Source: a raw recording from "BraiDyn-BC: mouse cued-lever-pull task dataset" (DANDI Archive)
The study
25 water-restricted, head-fixed mice learned over 15 sessions to pull a lever with the right forelimb within 1 s of a tone and hold it for water, during wide-field cortical imaging. The collection was made to relate cortex-wide activity to movement and learning.

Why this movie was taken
It is one excerpt of a day 6 session (45 of 116 trials rewarded), awake male VGluT1-Cre::Ai162 mouse VG1-GC#116, 109 days old. Excitatory neurons express GCaMP6s, reporting population calcium through intact skull, not single cells. Olfactory bulbs top, visual cortex bottom, left hemisphere left. Left panel: blue-excited fluorescence, fixed contrast. Right panel: blue minus violet dF/F, -3.6% (black) to +25.1% (white), against each pixel's 25th percentile in this clip; some vessel signal may remain. Each frame averages 9 raw frames (about 0.3 s), blurring fast events; 0 to 59.4 s, 199 frames; scale not recorded. Tones (0.2 s): 3.8, 30.8, 50.7 s (successful pulls); 45.8, 56.9 s (pulls too short). Water: 4.4, 31.2, 51.4 s. Lever pulls and licks also occur outside trials, with a long bout at about 4-17 s. The animal's body is not shown.

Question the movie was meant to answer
Where and when, if at all, does dorsal cortical activity change around tones, pulls, licking, water and other movement?

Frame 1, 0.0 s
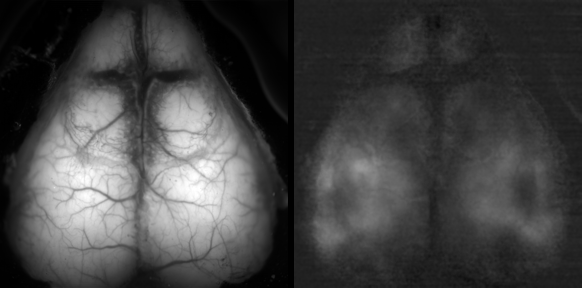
This is the dorsal cortex of an awake mouse, seen through the skull: the olfactory bulbs lie in front of the dark rostral rhinal veins and their junction with the sagittal sinus (anatomy as in PMC9253621), and behind them the two hemispheres flank that sinus, running from frontal motor areas through somatosensory and parietal cortex to visual cortex. When glutamatergic neurons fire, calcium enters through voltage-gated channels and GCaMP6s brightens, then dims over roughly a second, so each pixel pools many cell bodies and much neuropil. Blood absorbs light, which is why vessels look dark in the raw image; violet subtraction removes much, though perhaps not all, of the haemodynamic signal.

The task links a tone to a right-forelimb pull, whose main cortical control is in the left hemisphere, and then to licking and water. The experiment asks which areas each event engages, and whether activity stays local or spreads, in a mouse still learning.

Almost 4 s before the first tone, the cortex is already unevenly active. Broad, roughly mirrored patches in central somatosensory-parietal and posterolateral cortex stand modestly above baseline, strongest at a left focus probably in somatosensory cortex, while frontal, midline and posterior visual cortex stay near baseline. The lever is touched briefly at 0.1-0.2 s, but total body movement is low, so this may be the end of an earlier movement or spontaneous activity; no cue explains it.

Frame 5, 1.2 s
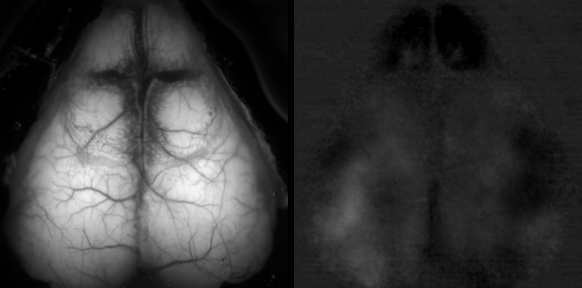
The shared excitation of the two hemispheres subsides over about a second, with no tone yet delivered. Central somatosensory-parietal GCaMP6s fades in near parallel on both sides, and the left somatosensory focus dims in place rather than travelling. That pace fits a population that has largely stopped firing while calcium is cleared and the slow indicator unbinds, so the opening patches were probably the tail of an earlier spontaneous or movement-linked episode.

By 1.2 s the pattern is lopsided: a weak oblique band lights up in left lateral cortex, probably whisker somatosensory cortex and its posterior border, beside faint posterior activity, while the matching right lateral region sits below baseline. Whisker input from the right side could do this, but whisking is not recorded here.

The olfactory bulbs also fall below baseline, right before left. Reduced mitral and tufted cell activity, perhaps from altered sniffing, is possible, but residual blood signal could contribute, as it likely does along the darkening posterior sagittal sinus.

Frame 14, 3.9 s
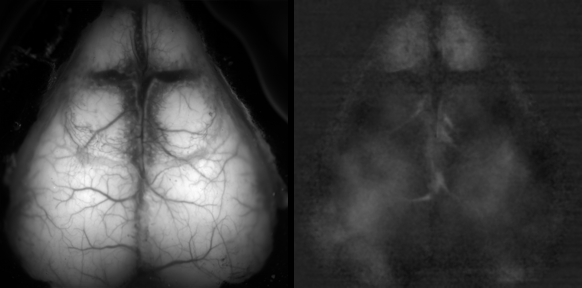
Before the tone, with no lever pull or lick recorded, the cortex moves through two opposing states. By 1.8-2.4 s, excitatory populations in frontal motor cortex become active on both sides (4-5% above baseline), while central somatosensory-parietal cortex only sinks to about baseline; the deepest trough is farther out, in right lateral cortex that probably includes whisker cortex. In the left posterolateral cortex, the focus shifts from probable whisker cortex toward lateral visual cortex. From 3.0 s the balance reverses: frontal GCaMP6s fades and mirrored central somatosensory territories rise, clearly so by 3.6 s. Callosal and shared thalamic input probably keep the hemispheres matched; unrecorded whisking or posture could drive the switch.

The bulbs rebound together, from below baseline at 2.4 s to above it by 3.6 s. Altered sniffing is possible, though blood signal could contribute.

The tone at 3.8 s thus arrives on existing activity, and 3.9 s is too early to credit the central pattern to it. The sharp signal along the sagittal sinus and its branches, faint already at 3.3 s and stronger now, is vascular in shape. The first lick follows at 4.0 s, so venous blood change or slight tissue movement as the animal starts to move is likelier than neuronal firing.

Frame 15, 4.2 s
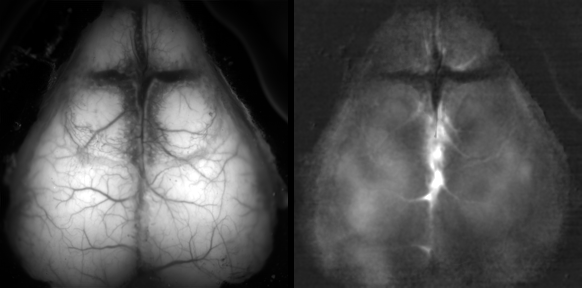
Within about half a second of the tone, as licking has begun (4.0 s) and the lever is pulled (4.4 s), excitatory populations across both hemispheres become more active, so the cortex is responding broadly rather than only in the left forelimb area. Sound, licking, forelimb movement and its feedback overlap within this frame, but licking leads the lever by about 0.4 s. From 3.9 s GCaMP6s climbs by about 6% of baseline in left central, lateral frontal and lateral orofacial-somatosensory cortex alike, and by about 4% in right central cortex. Central cortex is brightest chiefly because it started higher, so the new drive is widespread; patches beside the midline stay slightly dimmer.

The olfactory bulbs do not join the rise, so this is not one uniform gain change, although altered sniffing is only a guess.

The largest change tracks the sagittal sinus and its tributaries. It appears in the raw fluorescence too, while the residual sideways displacement is far too small to explain it; axial movement or less blood in the sinus could. In other mice, locomotion onset quickly lowers haemoglobin in large midline draining veins (PMC11931294). Some of the diffuse cortical rise may share such a source.

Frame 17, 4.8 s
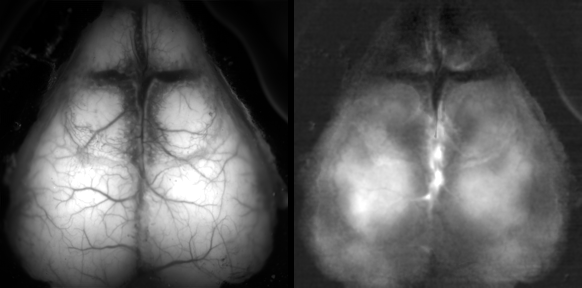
Excitatory populations in central somatosensory-parietal cortex are now strongly recruited on both sides as pulling and licking continue and water arrives at 4.4 s. The left territory climbs first, clearly by 4.5 s, and the right fills in by 4.8 s to form a near mirror image (about 22% and 18% above baseline). A left lead suits sensory feedback from the right forelimb, but that side also started higher. The later bilateral match suits whole-body movement, postural adjustment or licking, perhaps shared through callosal and thalamic pathways. The rise began before the water, so reward alone cannot explain it, and slow GCaMP6s may still be accumulating the pull's effect.

Engagement is selective: lateral frontal cortex rises moderately, while medial frontal patches and posterior midline cortex, probably retrosplenial and medial visual, lag. The bulbs fall back to about baseline, so they do not share the cortical drive.

The sinus signal jumped to its plateau by 4.2 s and has not grown since, whereas cortical tissue keeps brightening. Their different time courses make motion or blood a less likely source of most of this diffuse rise.

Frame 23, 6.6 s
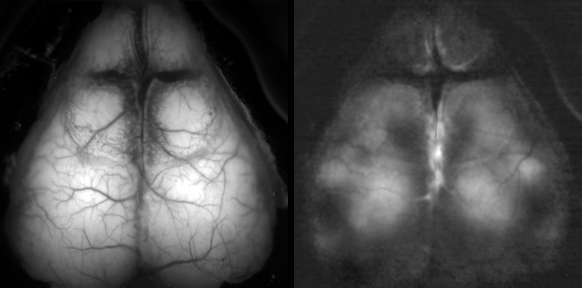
After one more brief rise to about 5.1 s, the widespread excitation recedes, although pulling and licking continue. Both central somatosensory-parietal territories peak together at 5.1 s and then lose about a third of their GCaMP6s over 1.5 s; the left starts higher and loses slightly more, so its lead shrinks to near-symmetry by 6.6 s. That would fit the fading of a transient drive from the tone, first licks and pull, leaving sustained bilateral input from ongoing movement or arousal.

As posterior visual and posterolateral cortex approach baseline, compact lateral foci stand out on both sides, sharper on the right from 5.1 s. They lie well in front of the field that right-whisker stimulation excited on the left of this mouse under anaesthesia, and of its mirror position. Orofacial somatosensory cortex is therefore likelier than whisker cortex, and input from the licking now in progress is plausible. Medial frontal patches remain dim, and the bulbs rise modestly above baseline.

The sinus signal persists while tissue fades. A darkening right lateral vessel suggests residual blood signal or motion, but cannot explain the broad foci.

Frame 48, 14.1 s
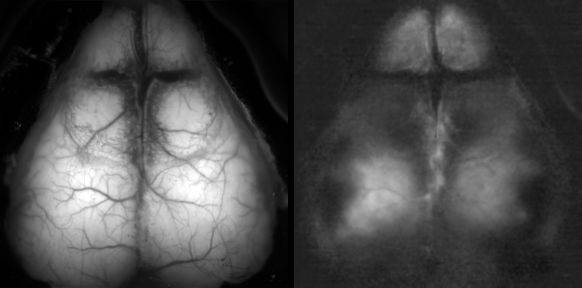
During the continuing pull-and-lick bout, the cortex narrows its activity to central somatosensory-parietal territories rather than sustaining the broad early response. Frontal excitatory populations dim, and the compact lateral foci, still present at 7.8 s, are gone by about 9 s. Ongoing licking or pulling therefore cannot by itself explain those foci; onset drive or adaptation is more likely. Flanking lateral cortex stays at or below baseline on both sides, possibly through reduced input or local inhibition.

The central territories weaken by 10-13 s, then the left regains GCaMP6s by 14.1 s, mostly toward its posterolateral edge, while the right changes less. The earlier near-symmetry was thus temporary; renewed right-forelimb feedback is possible, but so is spontaneous fluctuation.

The olfactory bulbs rise over several seconds and remain high from about 11.7 s, too slowly for one calcium transient. Sustained sniffing-related input is plausible, although blood signal could contribute. The sinus signal fades by 12.9 s and partly returns without a matching bulb change, so one shared artefact is unlikely.

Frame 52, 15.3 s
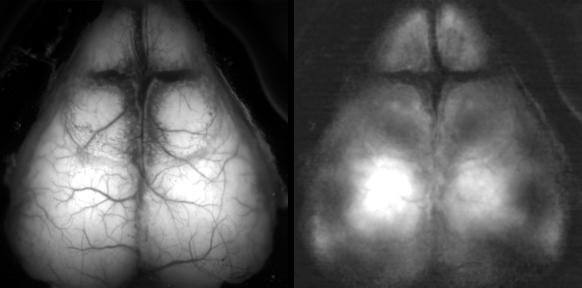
Without a new cue, the cortex enters a second wave of excitation late in the pull-and-lick bout, so the tone is not needed for this state. It is intense but more focal than the first: left central somatosensory-parietal populations reach the display ceiling from 15.0 s, which hides the true maximum, whereas lateral frontal cortex reaches only about half its earlier level. The left leads, building from about 13.5 s, and its peak moves from the posterolateral edge into the centre. The right counterpart changes little until 15.0 s, then joins more weakly as frontal cortex also rises. This order fits a vigorous right-forelimb pull, with feedback to left limb cortex before wider arousal or callosal recruitment. The lever and lick sensors are active throughout, but this bout is not resolved into single pulls.

Paired foci emerge at the posterolateral margins, probably auditory or temporal association cortex. With no task tone, self-generated sound or movement-related input is plausible. The lateral bands between them and the central territories stay comparatively dim, so recruitment remains selective.

The sinus stops standing out from neighbouring tissue, arguing against blood as the main source, although brighter lateral edges suggest some motion. The bulbs change little.

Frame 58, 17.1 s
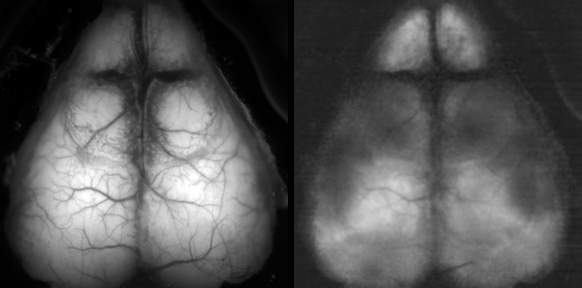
As licking stops at 16.3 s and pulling at 16.6 s, excitation moves from somatosensory cortex into the back of the brain. The left central population loses GCaMP6s fastest, dropping below the display ceiling by 15.9 s, while the right declines more slowly from a lower peak. The left lead therefore shrinks to near-symmetry by 16.5 s, as if a brief limb-related drive had ended over a shared bilateral input, though the left is modestly ahead again at 17.1 s.

The posterolateral foci meanwhile extend toward the midline and join the central territories by about 16.2 s. Visual cortex, still dim at 16.5 s, then rises broadly on both sides by 17.1 s as frontal cortex dims. Its rise starts within about half a second of the last pull, so a change in behavioural state or visual input as movement pauses is plausible; eye movement and pupil are not shown. Lateral bands remain low.

The bulbs also brighten late, perhaps with stronger sniffing. The sinus and several cortical veins darken relative to tissue from 15.9 s, probably a delayed blood response to the strong excitation, so blood may also shape the slower tissue changes.

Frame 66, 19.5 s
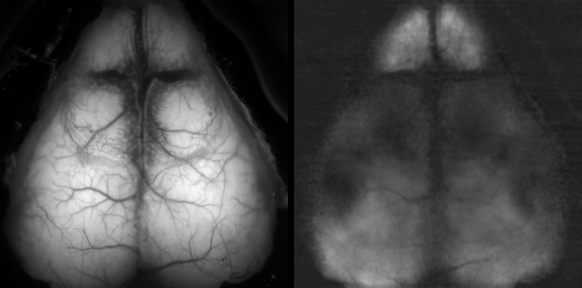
After a pause of little more than a second, the mouse pulls again from 17.9 s and licks at 17.8-18.4 s, yet excitatory populations in somatosensory cortex keep winding down while the back of the brain stays engaged. The central territories lose GCaMP6s on both sides, and the remaining left peak retreats toward their posterolateral edge by 17.4-18.0 s. Left visual cortex instead gains signal, strongest near its posterior margin at 18.3-18.6 s, before it too weakens by 19.5 s; the right reaches a lower plateau. Slow indicator decay cannot explain that late rise, so renewed visual or state-related drive is likely, though a delayed blood contribution remains possible. Pulling alone clearly does not guarantee a central surge.

Mirrored lateral pockets, probably whisker or lateral somatosensory cortex, deepen meanwhile, the right first by 18.0 s and the left by 18.6 s; the right then partly recovers. Less whisker input would fit, as would local inhibition.

The olfactory bulbs dip at 18.3-18.6 s, more patchily on the right, just after the licks, and rebound within a second. A brief change in sniffing is plausible on top of their sustained elevation.

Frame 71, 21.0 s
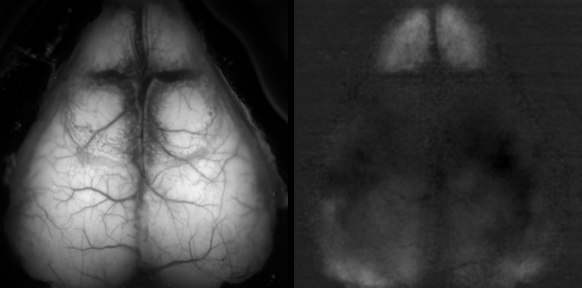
The cortex settles toward a quiet state in about 1.5 s as this later pull bout runs to its end at 20.1 s and body movement falls to half its session average. Excitatory populations lose GCaMP6s first in frontal cortex, near baseline by 20.1 s, while the central and posterior territories fade more gradually until 21.0 s. The left lead has gone: by 20.4 s the right central territory is equally active. Frontal quieting just before the lever is released would fit a withdrawal of movement and arousal drive. The posterior visual margins stay active longest, more on the left, so visual or state-related input probably outlasts the movement-linked activity.

The lateral troughs also move. Both deepen at 19.8 s, then the left shallows while the right extends forward and toward the midline, becoming deepest at 21.0 s in probable anterior somatosensory cortex. Reduced face or limb input, or local inhibition, is plausible, but a vein branches there, so blood could contribute.

The bulbs dim only in part and remain elevated, suggesting that sniffing-related drive, if that is their source, persists independently of cortical quieting.

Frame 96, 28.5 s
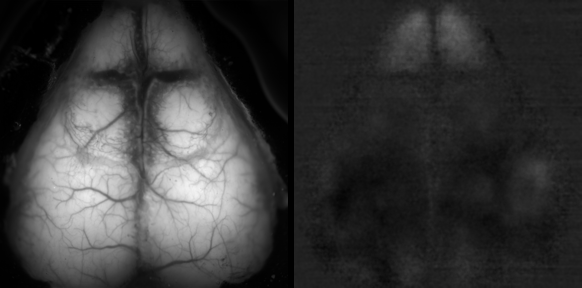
Without a tone, the cortex alternates between low and moderately active states that follow the animal's own movements, so the quiet at 21.0 s was only a pause. With the lever still at 22.2 s, central somatosensory excitatory populations fall below baseline on both sides while paired lateral foci, probably whisker cortex, stay lit; the two networks can evidently work separately. A self-paced pull from 23.1 s with a single lick is followed at once by the central territories, joined with the lateral foci by 23.4 s as the posterior visual margins fade. The lateral foci then weaken by 24.6 s, when the left central territory is broader than the right, and the pull ends at 24.8 s. Most of the cortex drops by 26.1 s. A brief pull at 26.6 s and licks at 26.7-27.0 s precede a second, weaker central rise, sharpest on the right at 27.3 s, which fades by 28.5 s, leaving mainly a right lateral focus.

That right-sided peak is not what right-forelimb feedback alone predicts, so licking, whisking or postural movement probably contributes. The sinus signal jumps at 26.7 s, before the central peak, suggesting early blood or motion change as movement starts.

The bulbs peak at about 24.6-25.2 s, then lose much of their long elevation by 26-27 s, possibly as sniffing eases.

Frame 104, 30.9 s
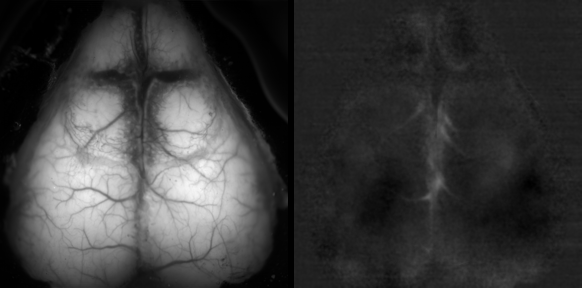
Before the second tone, with the lever still and no licks recorded, the cortex makes one more brief, right-biased excursion and then quiets, so this trial starts from a lower state than the first. The right lateral focus strengthens at 28.8 s, beside deep central troughs on both sides, then shrinks toward its posterior edge by 29.7 s. Excitatory populations in right central somatosensory cortex rise next, with a weaker left match at 30.0 s, and most of that GCaMP6s is gone by 30.6 s as a lateral trough opens behind it. Left whisker or limb input is plausible, as is a spontaneous wave.

The bulbs lose their elevation sharply by 29.4 s, partly recover, then fall again, probably with changing sniffing.

At 30.9 s, with the tone just sounded and the first lick arriving, central tissue is only faintly active, but the sinus and its tributaries light up as at 3.9 s. Movement onset, with either a fast loss of venous blood or slight axial tissue movement, could explain it; the frame also reaches the lever pull at 31.1 s, so the two actions cannot be separated here. A cortical response to the tone is not yet clear.

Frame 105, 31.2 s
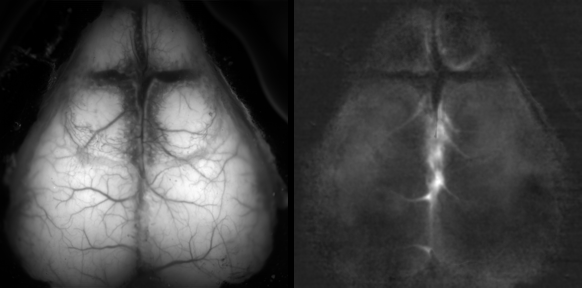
Within about 0.4 s of the second tone, as licks continue from 30.9 s and the lever is pulled from 31.1 s, excitatory populations in lateral frontal and anterior somatosensory cortex become modestly active on both sides (about 4% above baseline), the left a little stronger in a band running back toward lateral somatosensory cortex. The left central trough partly fills, but posterior and medial territories stay comparatively dim. Water arrives only now, so tone, licking, pull and limb feedback are the likelier drives, still inseparable.

The rise is weaker and more lateral than at the same stage of the first trial, when central cortex was already active. This supports the idea that starting state shapes the response, though two trials cannot establish it.

The sinus and its tributaries brighten far more than tissue and earlier than a neurally evoked blood response would normally develop. A rapid fall in venous blood at movement onset, as described for large draining veins during locomotion (PMC11931294), or axial brain movement is more likely; sideways displacement is too small, although edges along the right skull margin and right bulb leave some motion possible. Some of the faint diffuse cortical rise may share that source.

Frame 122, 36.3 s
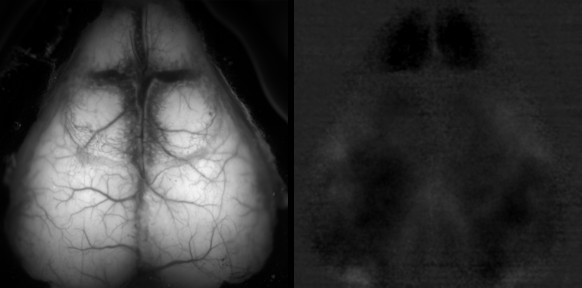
The second rewarded trial now gets its cortical response, which lasts little longer than the movement itself. After the water, excitatory populations in lateral frontal, orofacial-somatosensory and central cortex rise almost together to about 6% above baseline by 31.5-31.8 s, with weaker posterior activity. The frontal and lateral signals then fade while central cortex holds, so recruitment narrows toward the midline: left central cortex is strongest at its anterolateral edge at 33.0 s, and by 34.2-34.5 s mirrored central somatosensory-parietal territories reach a second, higher peak while posterolateral troughs persist. Licking ends at 33.7 s and pulling at 34.3 s, so orofacial input early and limb or postural feedback later would suit this order. Most GCaMP6s is gone by 35.4 s, about as fast as the indicator allows if firing largely stops. The first response outlasted this one, probably because that pull-and-lick bout continued.

The sinus signal drops out at 33.6 s, partly returns at 34.2 s and then fades, without a matching dip in central tissue, so the two have different sources.

By 36.3 s left central cortex is below baseline and both bulbs fall sharply, far more than the cortex. A pause or change in sniffing is plausible; a bulb-specific blood change is possible.

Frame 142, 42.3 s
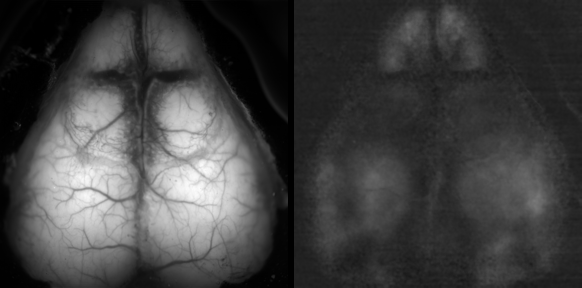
With no tone or water, the cortex cycles through separate networks, partly in step with self-paced movement. In a still period at 37.2 s excitatory populations form deep, mirrored central troughs while lateral foci and medial strips stay slightly active. The mouse then pulls at 37.7-38.5 s and licks at 38.1-38.5 s: lateral somatosensory cortex strengthens by 38.4 s, central territories follow at 39.3 s, and nearly all of this GCaMP6s is gone by 40.2 s. Reward is therefore unnecessary for this lateral-to-central shift, which could reflect orofacial then limb or postural input.

Visual cortex next lights up while the lever is untouched and frontal cortex is low, the left peaking at about 40.8 s and the right at 41.4-41.7 s. That staggered order suggests visual input or an internal wave rather than one synchronous command. A second self-paced pull starts at 41.4 s without a recorded lick, and by 42.3 s visual activity has faded while central activity returns, broader on the right with a sharp lateral focus; that side bias argues against right-forelimb feedback alone.

The bulbs swing from deep suppression to elevation between 37.2 and 38.4 s, as movement resumes, then dip and rebound alongside central cortex. Linked sniffing and arousal are plausible, but shared blood changes could contribute.

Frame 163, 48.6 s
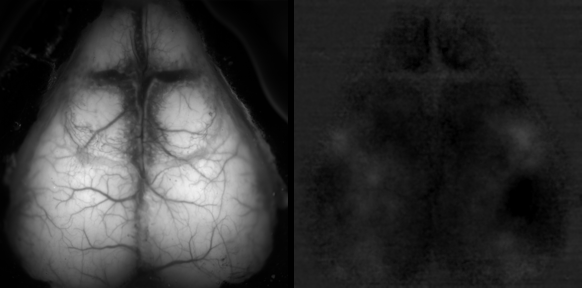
A pull that earned no water still engages the cortex, so reward is not needed for the somatosensory response. Before the tone at 45.8 s, in a nearly motionless period, a ring of lateral activity around both central territories fades, and by 45.6 s excitatory populations there sit in deep, mirrored troughs while the bulbs also lie far below baseline. Licks at 45.9-46.8 s and the pull at 46.2-47.0 s follow. Lateral frontal and orofacial cortex rise by 46.2 s, and by 46.5 s the left central territory leads a broad response, staying stronger than the right at 47.4 s (about 10% against 7%). This fits right-forelimb feedback with bilateral postural or arousal drive, although the tone and licking cannot be separated from the pull. Strong central activity from so low a start weakens my suggestion that starting state sets the response.

The sinus flare begins at 45.9 s, with licking and just before the lever moves, is near full size by 46.2 s and is gone by 47.4 s while tissue stays bright, favouring blood or motion change at movement onset. The bulbs recover only from 47.1 s, perhaps as sniffing resumes.

By 48.6 s most GCaMP6s has faded, leaving small anterolateral foci and a deep right lateral trough. Without water, the mouse stopped licking and pulling by 47.0 s.

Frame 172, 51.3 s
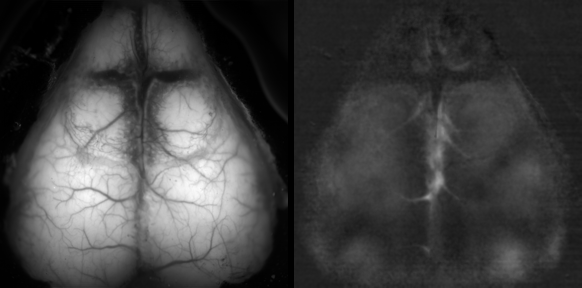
Before the third rewarded trial, with no pulls or licks and little body movement at first, activity shifts to the back of the brain as the front quiets. Excitatory populations in visual cortex light up on both sides from 49.2 s, strongest on the left at 49.8 s, and by 50.4 s each side divides into a more medial focus and a lateral arc. The right medial focus lies within the field that a left-eye flash excited in this mouse, so primary visual cortex with a higher lateral area is likely. Frontal and central somatosensory cortex meanwhile sink into troughs. As at 41 s, no task cue precedes this; eye movement, changing visual input or a resting-state fluctuation could drive it.

After the tone at 50.7 s and the first lick at 50.9 s, the sinus and its tributaries flare by 51.0 s. Frontal tissue also begins to rise then, before the lever moves at 51.3 s, and the tissue pattern is clear by 51.3 s. Lateral frontal and left somatosensory populations lead, with a right lateral focus and a fading visual response. Tone or licking can therefore start this response, with pull and limb feedback adding to it; reward comes too late. Edges along the right skull margin leave some motion possible, which may inflate the diffuse rise.

The bulbs rise briefly at 49.5 s, fall deeply by 50.7-51.0 s and partly recover, perhaps with sniffing.

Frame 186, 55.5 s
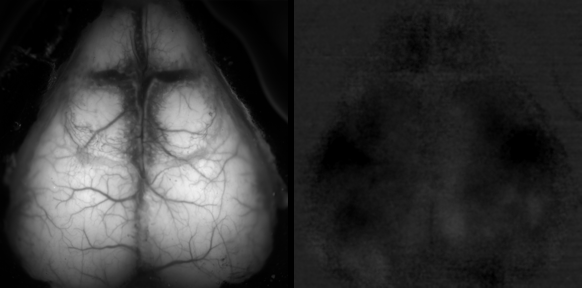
The third reward trial recruits cortex broadly, then narrows it to somatosensory territories, much as in the second. By 51.9 s, half a second after water, excitatory populations in lateral frontal, lateral and central somatosensory cortex are all active on both sides at roughly 9-14% above baseline, with a sharp right lateral focus in probable orofacial cortex, while medial frontal patches stay dim. Frontal GCaMP6s is halved by 52.8-53.1 s, but the mirrored central territories persist to 54.0 s, when the right is the broader, shortly after licking and pulling stop at 53.6 s. An early drive from licking and pull, then bilateral postural or limb feedback, is plausible, and a similar order accompanied self-paced movement without a cue.

Most of this signal is lost by 54.9 s, so firing probably dropped abruptly across both hemispheres once movement ended. A right posterolateral remnant then fades, and by 55.5 s deep paired troughs occupy probable orofacial somatosensory cortex, in front of the whisker field, perhaps from the end of licking or local inhibition.

The bulbs, near baseline at 51.9 s, rebound by 52.8-53.1 s, dip and are elevated again from 54.3 to 54.9 s, as cortex quiets, then fall below baseline by 55.5 s. Sniffing-related drive, if responsible, is therefore not simply locked to cortical arousal.

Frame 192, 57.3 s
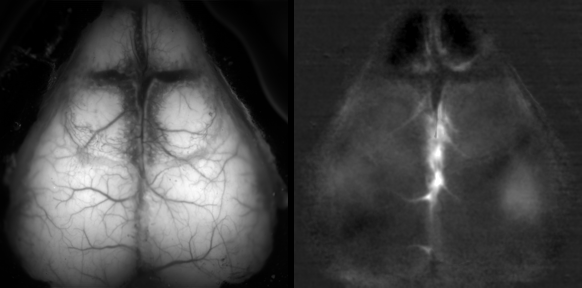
Before the fifth tone, in another nearly still period, the cortex leaves its trough by switching on separate motor and sensory territories, so this activity cannot be a response to the tone at 56.9 s. From 56.1 s, excitatory populations in medial frontal cortex, probably secondary motor cortex, gain GCaMP6s on both sides; these patches stayed dim relative to their surroundings after rewarded tones. A right lateral focus joins by 56.4 s and is strong by 56.7 s, with a weaker left match. It mirrors the field that right-whisker stimulation excited on the left of this mouse, so spontaneous whisking is plausible, as is movement preparation. The trough just in front is probably orofacial cortex.

After the tone, licking starts at 57.0 s and the sinus and its tributaries flare from 57.0 s to 57.3 s, before the lever is pulled at 57.6 s. The pull therefore cannot cause that flare; licking or other movement onset, with venous blood or tissue displacement, is likelier. Tissue gains a modest, diffuse signal of about 3% by 57.3 s in frontal, lateral and central cortex, and the frontal patches lose definition. This early rise also precedes the pull, so tone or licking could start it, though the sinus artefact may inflate it.

The bulbs sink far below baseline by 56.1 s and stay low until licking begins, perhaps with reduced sniffing.

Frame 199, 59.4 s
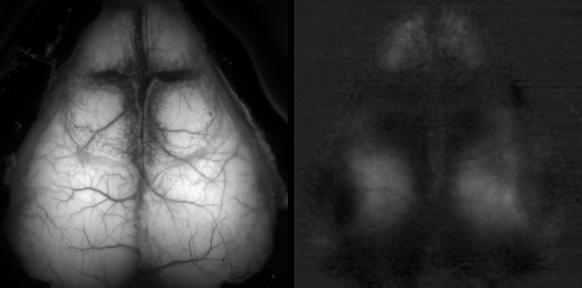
The fifth trial gets its cortical response after all, again without water, as the lever is pulled at 57.6-59.1 s and licks continue to 58.2 s. By 57.6 s excitatory populations in left central and lateral somatosensory cortex become active, while on the right the lateral focus that preceded the tone is still strongest. Right-sided activity then shifts toward the midline; its central territory, only slightly behind at 57.6 s, overtakes the left by 57.9 s and is the stronger at 58.5 s. The clear left lead of the fourth trial is therefore missing, so bilateral postural, licking or arousal drive fits better than right-forelimb feedback alone, and the tone could contribute. Frontal GCaMP6s then fades, leaving mirrored central territories active at 59.4 s, with medial frontal and visual cortex low. Reward is thus unnecessary for this narrowing, which probably reflects movement or internal state.

The sinus signal decays gradually through 58.8 s. That suits slow venous blood change or a held posture better than a single brief jolt.

The bulbs climb from suppression to above baseline between 57.9 and 58.8 s, perhaps as sniffing resumes, but blood change remains possible.

